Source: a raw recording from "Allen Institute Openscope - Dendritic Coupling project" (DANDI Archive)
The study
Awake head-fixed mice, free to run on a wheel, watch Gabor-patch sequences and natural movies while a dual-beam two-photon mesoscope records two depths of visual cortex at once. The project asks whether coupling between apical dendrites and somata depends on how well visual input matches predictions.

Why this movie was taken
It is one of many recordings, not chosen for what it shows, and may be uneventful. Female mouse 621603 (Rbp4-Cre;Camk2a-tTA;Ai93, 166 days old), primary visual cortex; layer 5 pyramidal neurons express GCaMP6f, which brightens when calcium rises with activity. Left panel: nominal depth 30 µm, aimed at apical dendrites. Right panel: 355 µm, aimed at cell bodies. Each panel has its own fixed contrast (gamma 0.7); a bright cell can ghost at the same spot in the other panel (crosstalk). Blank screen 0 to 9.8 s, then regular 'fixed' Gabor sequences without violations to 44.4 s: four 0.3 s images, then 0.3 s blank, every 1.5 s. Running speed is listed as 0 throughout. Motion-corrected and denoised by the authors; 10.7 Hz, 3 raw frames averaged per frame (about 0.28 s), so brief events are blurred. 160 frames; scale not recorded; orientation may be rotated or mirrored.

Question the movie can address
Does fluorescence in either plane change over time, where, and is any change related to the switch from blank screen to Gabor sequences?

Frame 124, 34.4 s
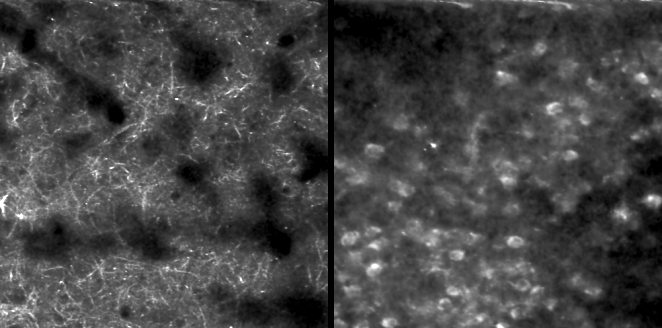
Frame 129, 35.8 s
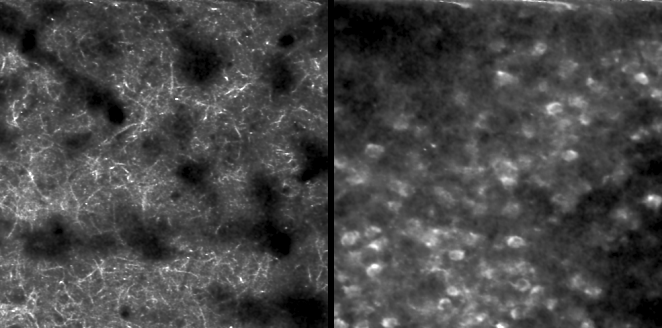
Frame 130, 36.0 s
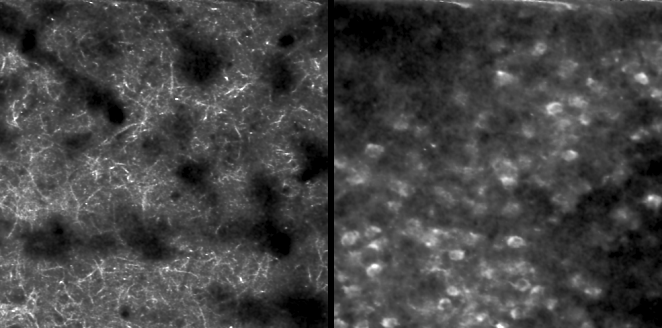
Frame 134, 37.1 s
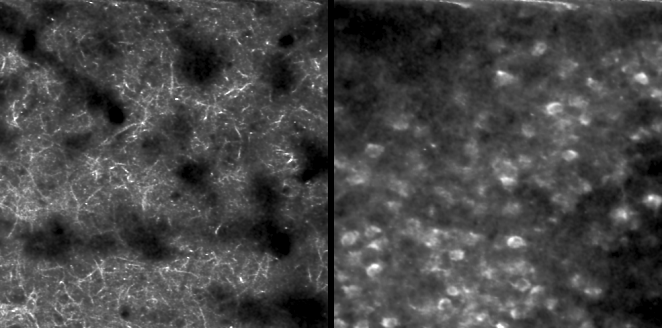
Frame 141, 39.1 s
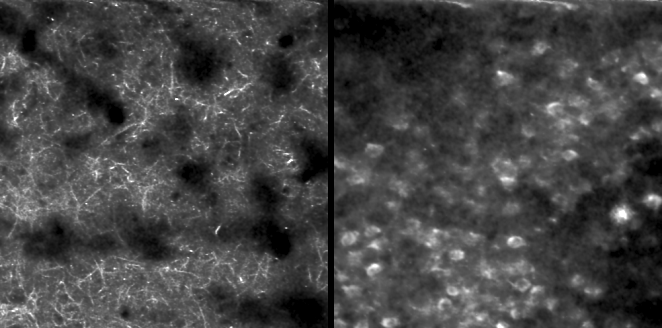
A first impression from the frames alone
One layer 5 soma fires three times, and the tuft branches above it follow only the larger bursts. Frames: the soma is weakly active at 34.4 s with the fork dark, strong at 37.4 s with the fork and short segment bright, and active again at 38.8 s with weaker returns of both. If the panels are registered, the fork lies close to directly above the soma, as one neuron's tuft could. Established: small somatic events in V1 layer 5 can be lost on the way to the tuft. Inference: this may be a graded or threshold transfer within one cell. The alternative is separate cells sharing input.

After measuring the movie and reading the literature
Weak cell-body event missing from surface branches
A deep visual-cortex neuron lit up three times in five seconds, and two fine branches near the brain surface, probably its own, clearly lit up with it only on the two stronger occasions, as expected from earlier work showing that weak activity often fades before reaching far dendrites.

What cannot be shown comes first. There is no z-stack to trace a trunk, no full-session record and no undenoised data. The one test of size dependence across movies failed: time-shifted data chosen the same way show the same pattern.

What the reader saw is there. One layer 5 soma, quiet for the first half minute, became active three times: weakly at 34.4 s and strongly at 37.4 and about 39 s. The fork and lower segment stayed dark at the one weak event and lit up at both strong ones. This holds on never-clipped pixels and when the measured pixels are re-chosen from the third event alone: the weak event was 0.66 of the third in the soma, but 0.03 in the fork and 0.15 in the lower segment, within quiet-period fluctuation. Two further branches are less clean. They rose slightly at the weak event, more than in quiet periods, and followed the third event poorly. The rise matches, in size and timing, the smear that the authors' denoiser puts ten movie frames either side of any bright event, but a weak real response there is not excluded.

Do the branches belong to this soma? For the fork and lower segment, probably. Of 120 deep sites, the only ones active at both strong events are this soma and its halo, and a thin process leaves the soma toward the fork at one of three events. The soma's own crosstalk ghost is a faint blob elsewhere. Against this, the strongest event was a wider population event, the two extra branches match another deep patch better than the soma core, and expression is dense.

One recording speaks against a simple size rule. Six days earlier in the same mouse a soma at the same place built up slowly and fired for about three seconds while these branches stayed essentially dark. It may be another cell; deep-plane alignment is poor. Soma-branch pairing itself recurs in 4 of 5 other movies, far above time-shifted chance.

Frame averaging and denoising could have hidden a brief weak tuft event; they could not have created the two-peaked coincidence 55 pixels away. Threshold, graded transfer and indicator nonlinearity cannot be told apart from three events, and no link to the visual sequence could be tested.

The general finding is in print. Francioni and colleagues (PMC6974354) followed traced layer 5 cells in awake mouse V1 and found about 40% of somatic transients, mostly small, lost before the distal tuft. Nothing new is established here; the unequal branch responses to the third event rest on a single pair of events.

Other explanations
1. Separate cells sharing input, 30%. For: event 2 is a wider population event (18 of 120 deep sites active); the two extra segments match another deep patch better; a soma at this place fired without the branches on another day. Against: no other deep site is active at both strong events, and a process points at the fork. The true partner could lie outside the imaged plane. A z-stack would settle it.
2. Crosstalk: rejected for fork and lower segment. The soma's ghost is a faint blob near its own position in L (21 against 308 in R at event 2); the fork, 55 px away, is 277.
3. Denoiser hiding a brief weak tuft event at frame 124: about 15%. The smear is real. Against: isolated L events as small as 25 units survive; a proportional fork or lower-segment event would be about 35 (0.32 of 110).
4. Indicator nonlinearity or detection floor: cannot be separated from a true threshold. A power law through events 2 and 3 also predicts little at event 1 (inference).
5. Motion, bleaching, running: unlikely. Running is zero; changes are local and two-peaked.
6. Visual locking: onsets 0.28-0.52 s into the 1.5 s cycle; three events cannot test it.

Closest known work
Nearest, opened: PMC6974354 (Francioni et al. 2019; passages read). Same: awake mouse V1 layer 5, soma and tuft imaged semi-simultaneously; about 40% of somatic transients, mostly small, fade before the distal tuft; only 1.4% of tuft events lack a somatic event; sibling tuft branches highly correlated. Captions suggest Fig. 3B-C and Video 1 show this kind of event (Video 1 is soma to trunk), and the text reports some relatively large somatic events missing distally. Differs: sparse labelling, traced cells, many events; here dense expression, one soma, three events, denoised data. Left as new: nothing established; only the unequal branch response to event 3, untested.
PMC10860604 (passages read): same programme and stimulus type, unpaired compartments.
Not opened: PMC10192216 (its data descriptor), PMC4358988 (bursting and coincidence detection in V1 layer 5), PMC13537764 (frontal tuft versus soma encoding). Beaulieu-Laroche et al. 2019 is cited in PMC6974354 but was not found in search and was not read.

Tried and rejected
- Pixel-count correlation against shifted nulls: not discriminating (1099 observed, null up to 1151).
- Maximum pair correlation against shifted nulls: uninformative (null up to 0.98 in the main movie, 0.99 elsewhere).
- Cross-movie size dependence: given equally by time-shifted data.
- Frame-125 step in the tuft as a weak real response: best explained as denoiser leak, but for the two extra segments not excluded.
- Treating all four branches as equally clean followers: narrowed to fork and lower segment after a check.
- Earlier count of 3 of 200 tuft sites active in both windows used a stricter own-maximum rule; the noise-based rule gives 5 of 200.
- First registration script failed; redone in checks.

